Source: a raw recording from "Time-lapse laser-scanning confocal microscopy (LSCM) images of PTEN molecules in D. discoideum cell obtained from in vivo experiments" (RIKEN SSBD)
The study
The authors built a simulator of fluorescence microscopy images and used real recordings as references. The archive holds two unrelated live-cell confocal recordings, one of a rat PC12 cell and this one of Dictyostelium; neither is a control for the other.

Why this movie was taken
It is a real reference recording of bulk fluorescence, not a simulation or single-molecule imaging. It shows one living Dictyostelium discoideum cell in a confocal section (Nikon A1, 60x). Left, red: PTEN-HaloTag labelled with TMR (PTEN converts PIP3 to PIP2). Middle, green: PH domain of Akt/PKB fused to EGFP, which binds PIP3. Right: merge. Treatment is not recorded; actin polymerization inhibited without chemoattractant is only an inference. No stimulus is recorded. There are 10 frames in file order; frame 9 is black because its file duplicated frame 8. The time step is unknown (5 s in the paper, 1.206 s in the archive, possibly much wider), so speeds, periods and directions of travel cannot be read. Source pixels are 0.414 µm, enlarged 6x; each panel is 21.1 µm wide. The brightest pixels are saturated, and bleaching was not corrected here.

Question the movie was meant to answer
How are PTEN and the PIP3 reporter distributed in the cell, relative to each other, and does this differ between frames?

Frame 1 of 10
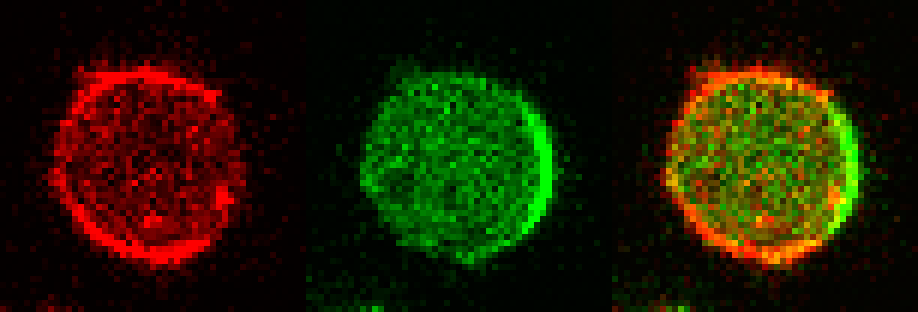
This single Dictyostelium cell sorts its plasma membrane into two lipid territories. PI3-kinase makes PIP3 from PIP2, and PTEN converts it back. PTEN shuttles between cytosol and membrane, and other work shows that PIP2 stabilizes its binding (PMC7048775) while PIP3 suppresses it (PMC6203803). Such mutual exclusion can make the membrane switch locally between two states, even without chemoattractant. The PH-domain reporter is a passive reader: it leaves the cytosol wherever PIP3 accumulates. The recording asks how the two proteins divide the membrane, and whether that division changes.

The cell is already polarized in its lipids. The PH domain is concentrated in one crescent covering roughly a quarter to a third of the outline, so PIP3 is high there, while the rest of the reporter is spread through the cytosol. PTEN lines most of the remaining membrane and is weak along the middle of the crescent. The separation is imperfect in two ways. PTEN and reporter overlap near one end, where a PTEN-rich spot lies at or just inside the membrane. PTEN is also thin along a stretch opposite the crescent, where no PH arc stands, so weak PTEN does not by itself mean high PIP3.

The cell, about 12 µm across, is nearly round and does not bulge at the PIP3 crescent. That would fit blocked actin assembly, but the treatment is unrecorded. One frame cannot show whether the crescent is stable or moving.

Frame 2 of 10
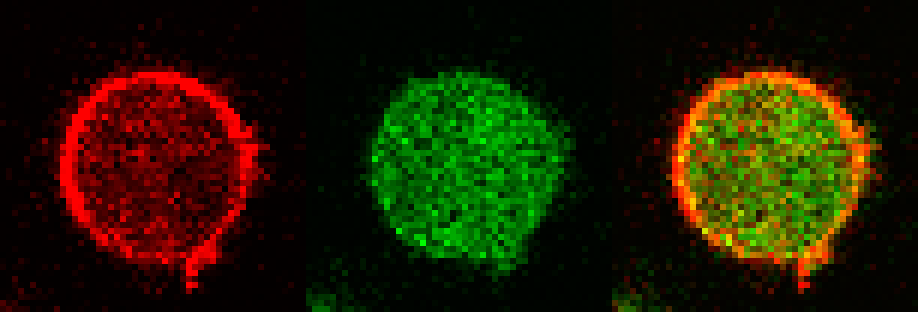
The membrane in this section has switched to a nearly uniform PTEN-rich, PIP3-poor state. The PH domain has left its crescent and now fills the cytosol, which is about 15% brighter while the cell's total PH signal has hardly changed, as expected if released reporter returned there. PTEN now lines the stretch it was nearly absent from, so the gap in frame 1 was a reversible state of that membrane, not a fixed lack of binding sites. Probably PTEN rebound as PIP3 fell and helped convert the rest to PIP2, but with no intermediate frame the order is unknown. The PIP3 patch could also have moved out of the optical plane. PTEN has thickened on the opposite flank too, where no PIP3 arc had stood, so loss of the crescent is not the only change in its binding.

PTEN is not perfectly even: it has thinned along part of the lower membrane that was strongly lined before, without a clear PH patch there. So low PTEN need not coincide with detectable PIP3. A small PTEN-lined projection now extends near this stretch without PH enrichment; it may be a retraction fibre or filopodium, and does not settle whether actin is blocked.

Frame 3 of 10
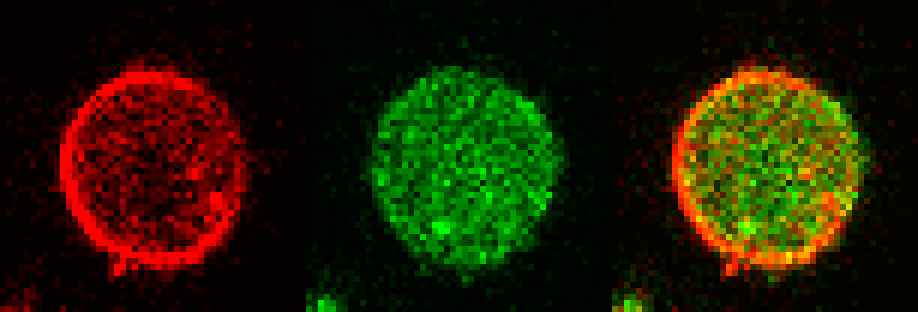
PTEN has left one side of the cell and returned to another, so the nearly uniform PTEN-rich state did not last. The right-hand membrane, strongly lined one frame ago, now carries PTEN little above the cytosolic level, while the lower membrane that had thinned is lined again. The binding capacity of a given stretch therefore goes down as well as up.

PIP3 has probably risen weakly along the same side. The PH domain forms no full crescent and remains mostly cytosolic, but two short bright segments lie toward the two ends of the PTEN-poor stretch, and along that stretch as a whole the reporter is about a fifth stronger than on the rest of the rim. The two proteins are thus still arranged reciprocally, as in frame 1, only with much less PIP3. This could be a crescent building up, with PTEN already gone, or one fading before PTEN rebinds; later frames could favour one. Local tilt of the membrane could weaken the PTEN line, but would not add PH signal.

PTEN thickens into a spot just inside the membrane where its arc ends, recalling the spot at the border in frame 1. A PTEN-lined projection now sits elsewhere along the lower edge; whether it is the same one is unknown.

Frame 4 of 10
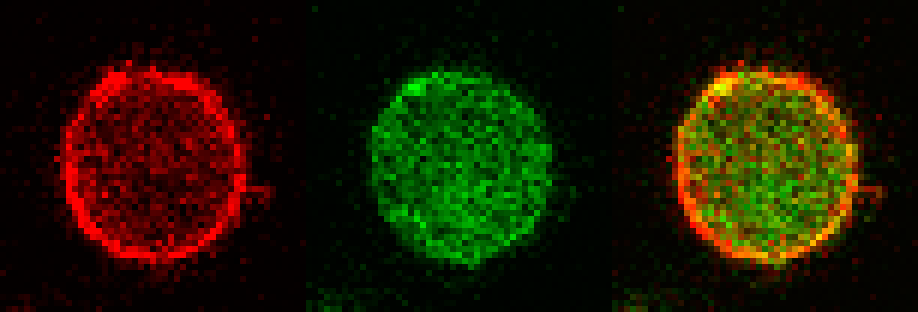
PTEN has rebound along the right-hand membrane, so the cell is again lined almost all the way round, as in frame 2. This is the second time that this side has refilled, which supports reversible switching of the membrane rather than a fixed pattern of binding sites. No PH crescent stands there now. That fits frame 3 having caught the end of a PIP3 episode, with PTEN rebinding last, but the unknown interval could hide a whole crescent.

At the upper left, PTEN and the PH domain are enriched together in a small patch. The reporter there is about twice the cytosolic level, which free cytosolic reporter could not give, so the membrane probably holds PIP3 beside PTEN. Strict mutual exclusion would not predict this. The patch may be a border or transition zone, or a membrane fold that puts PIP3-bearing and PTEN-bearing membrane into the same pixels. Elsewhere the reporter is mostly cytosolic, with only faint rim brightening.

The PTEN spot inside the lower right membrane is gone, so it was transient or left the section. A faint PTEN-bearing projection now extends from the right side, while the lower one is no longer seen.

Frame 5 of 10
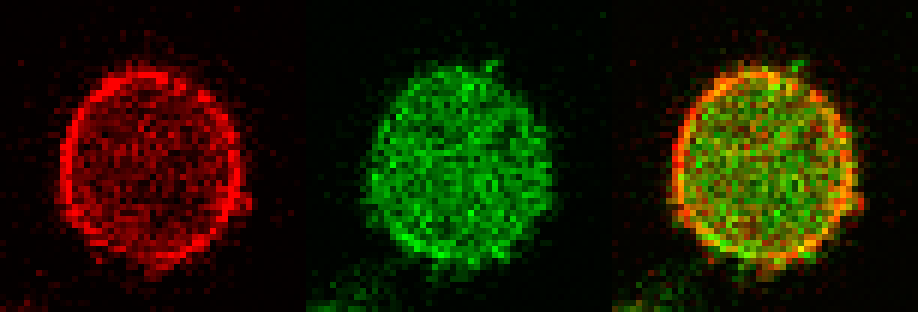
A short stretch of lower-left membrane has begun to look PIP3-rich: the PH domain is concentrated there in a thin arc, while PTEN, which lined it strongly one frame ago, is now weak and broken. This is the clearest reciprocal pairing since frame 1, and it fits local switching in which PIP3 build-up and PTEN loss reinforce each other. Whether the arc is a growing crescent or a shrinking one is unknown. It is small, and most of the reporter remains cytosolic.

The patch at the upper left that held both proteins has lost its PH enrichment but keeps PTEN, as expected if PIP3 there was removed, though a fold leaving the section would look similar. PTEN also becomes patchy along the upper right without a clear PH arc, so the pairing is again incomplete.

A small projection at the top carries the PH domain with little PTEN, unlike the earlier PTEN-lined ones; its brightness could be PIP3 or simply cytosol.

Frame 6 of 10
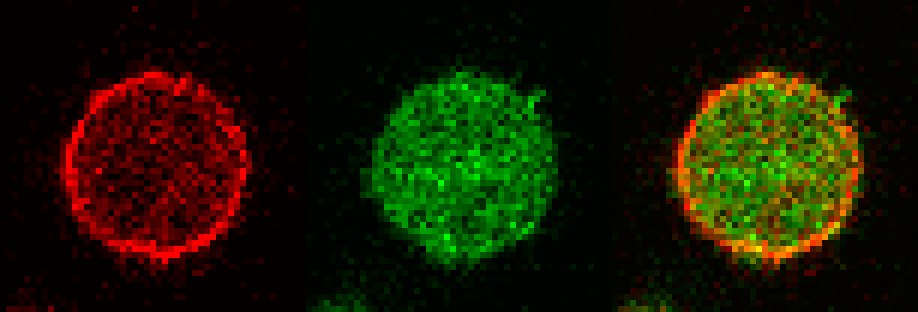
The short PIP3-rich arc at the lower left has not lasted. The PH domain no longer forms a line there, and PTEN again lines most of that stretch, so the cell is back near the PTEN-rich, PIP3-poor state of frames 2 and 4. Frame 5 therefore caught either a weak PIP3 episode that failed to spread or the end of a larger one. Probably PTEN rebound as PIP3 fell and helped hold it down, but the order is hidden between frames.

The reporter is mostly cytosolic. Small bright spots remain near the bottom and lower right edge, where they overlap PTEN; they are too close to the cytosolic grain to count as new PIP3 patches.

PTEN stays thin and broken along the upper right, still without a PH arc, so low PTEN alone does not guarantee detectable PIP3. A PH-bearing, PTEN-poor projection now stands on that side rather than at the top; whether it is the same one is unknown.

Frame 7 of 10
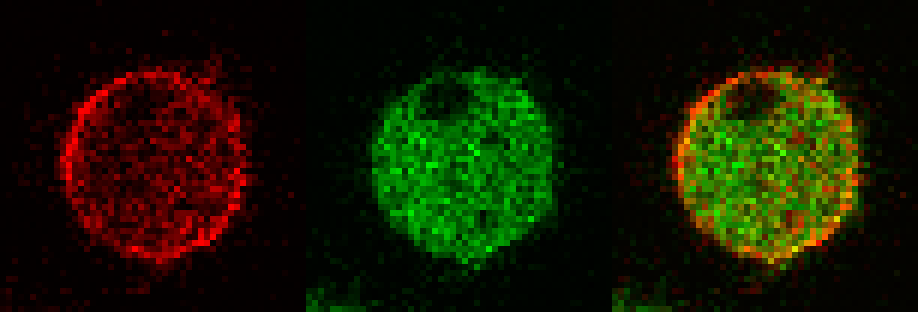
A round compartment about 3 µm across now lies just under the upper membrane, where cytosol stood in frame 6. It shuts out both proteins: the PH domain falls to under a fifth of its cytosolic level and PTEN to about a third. That points to a fluid-filled vacuole. Its size and position against the membrane fit a contractile vacuole, which collects water and expels it at the surface. Only a just-closed macropinosome is made unlikely by the lack of a PH ring, because in other Dictyostelium work macropinosomes keep the PIP3 reporter for only some seconds (PMC7616836); an older endosome remains possible. The vacuole may have filled since frame 6 or drifted into the section.

PTEN has thinned again along the lower-left membrane, where the PIP3 arc stood in frame 5, but the PH domain forms no line there now. This stretch therefore loses PTEN repeatedly, with or without detectable PIP3. PTEN still lines the upper left and lower right. Its rim is weaker overall, but the cytosolic PTEN has dimmed too, so bleaching explains more of the loss than release, which would brighten the cytosol.

The reporter remains cytosolic, so no clear PIP3 crescent has returned.

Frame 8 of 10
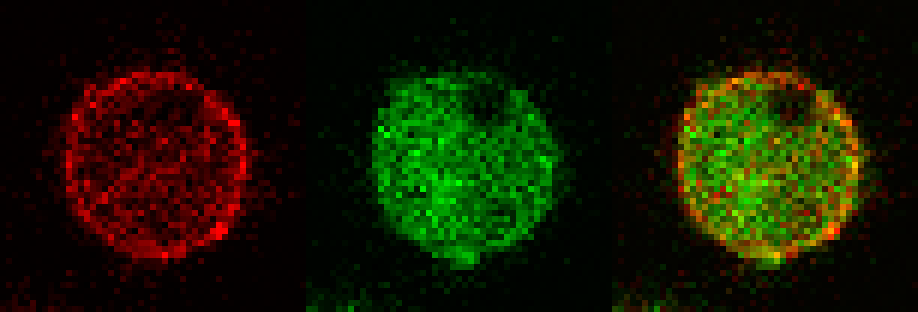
PTEN is again spread around nearly the whole membrane, but thinly. The more even rim comes mainly from loss at the upper left, which was strongly lined in frame 7 and has fallen by more than a third relative to the cytosol. The lower-left stretch that had thinned has regained little and remains among the weaker parts of the rim, so its recovery is partial at best. The PH domain forms no crescent and stays mostly cytosolic, also along both weakened stretches. PTEN can therefore leave a well-lined region without a PIP3 arc being caught there. The whole cell is in a PIP3-poor state, with less contrast between PTEN-rich and PTEN-poor membrane than before.

At the bottom, a small bulge carries the PH domain, with PTEN mostly at its base. It could be a local PIP3 patch or simply a bleb filled with cytosolic reporter; its signal is close to that of the cytosol, so bleb-like filling is at least as likely.

The compartment excluding both proteins now lies under the upper right membrane, a little over 2.5 µm from its earlier place, where cytosol has returned. The vacuole may have drifted, or one may have emptied while another of the same size filled; no discharge was seen. It still has no PH ring. A contractile vacuole remains the better fit, though an older endosome is not excluded.

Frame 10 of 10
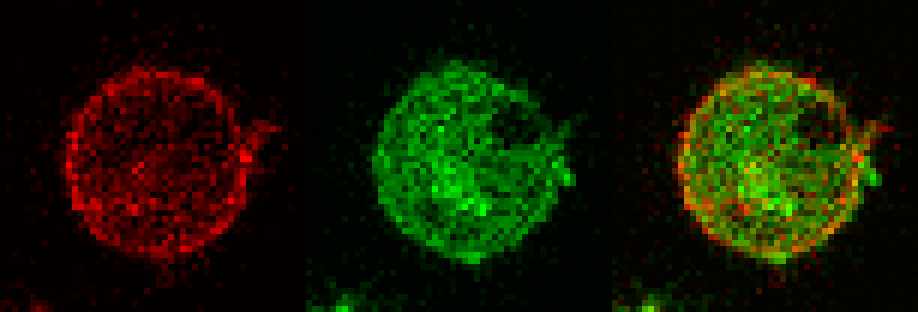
The membrane remains PIP3-poor: PTEN lines almost the whole outline and the PH domain forms no crescent. PTEN is still weaker along part of the lower left, again with no PH arc, while the upper left has partly refilled. With a frame missing here, a brief PIP3 episode could have gone unseen.

On the right side, PTEN runs into a thin projection, while a small knob beside it carries bright PH domain with little PTEN. The knob outshines most of the nearby cytosol, so a local PIP3 patch is possible, but its size leaves cytosolic filling open. The reporter is also concentrated in a region deep inside the cell, already hinted at in frame 8. PTEN is raised there too, so this is more likely a region of cytosol with fewer organelles, or the nucleus, than membrane PIP3.

The vacuole-like compartment lies still farther round toward the right, similar in size and again without a PH ring, which makes one persisting vacuole somewhat likelier than replacement.

Across the movie, PTEN and PIP3 exclude each other clearly in frame 1, briefly in frame 5 and weakly in frame 3. Elsewhere PTEN redistributes without a detectable PIP3 counterpart, so regular alternation is not shown.

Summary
The cell divides its plasma membrane between two lipid states. From other work, PI3-kinase makes PIP3, PTEN turns it back to PIP2, and PTEN binds best where PIP3 is low, so each state tends to sustain itself (PMC6203803). In actin-inhibited cells, excitable Ras activity drives the PIP3 domains (PMC6432713); Ras is not imaged here. The time step is unknown, so times here are frame numbers.

In frame 1, PIP3 holds the PH domain in one crescent, and PTEN lines most of the remaining membrane, thinly on the flank opposite. By frame 2 the crescent is gone from this section, the reporter is cytosolic, and PTEN has bound both the vacated stretch and that flank. PTEN leaves the crescent side again in frame 3, with a weak PH rise there, and returns by frame 4. A short PIP3 arc with weak PTEN appears at the lower left in frame 5 and is gone by frame 6. PTEN thins there in frame 7 and recovers little in frames 8 and 10, while the upper left loses PTEN in frame 8. The cell ends PIP3-poor, with a dim but nearly complete PTEN rim. It stays nearly round throughout, with small projections and, late on, a vacuole-like compartment. Total PTEN signal falls by about 40% from frame 2 to frame 10, in rim and cytosol together, so mostly through bleaching.

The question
The movie answers partly. Frame 1 clearly shows a reciprocal distribution: PTEN is weak along the middle of the PIP3 crescent, with overlap near one end. Frame 5 repeats this over a short arc, and frame 3 shows it weakly along the right side. The distribution does differ between frames: the reporter is mostly cytosolic in frames 2–4, 6–8 and 10, while PTEN lines nearly the whole outline or thins locally. Exclusion is incomplete, since frame 1 (opposite flank), frame 2 (lower membrane) and frame 7 (lower left) show PTEN-poor membrane without a clear PIP3 arc, and frame 4 shows a patch with both. One section of one cell, without usable timing and with frame 9 missing, cannot show which protein moves first, regular oscillation, travelling waves or cause.

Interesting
1. PTEN is thin on membrane without detectable PIP3 (opposite the crescent, frame 1; lower left, frame 7). PTEN binding may depend on more than PIP3, or PIP3 may be below the reporter's detection limit, as frame 3, where the PH rise is slight, suggests. Confidence is moderate for the mismatch, low for the cause. Test: fast volumetric imaging with a PIP2 sensor and an independent membrane marker, with and without PI3-kinase inhibition.

2. A compartment about 3 µm wide that excludes both proteins lies under the membrane at successive positions in frames 7, 8 and 10, without a PH ring. It may be one drifting contractile vacuole; postlysosomes in other work averaged only 1.5 µm (PMC7262877). Confidence is moderate for a vacuole, low for its type and for its being a single one. Test: label with dajumin-GFP, compare fluid-phase dextran uptake, and change osmolarity.

3. Some projections carry mainly PTEN (frame 3), others mainly the PH domain (frame 5 and the knob in frame 10). They may differ in lipids, or be retraction fibres and cytosol-filled blebs. Confidence is low at this pixel size. Test: higher-resolution imaging with membrane, actin and free cytosolic markers.

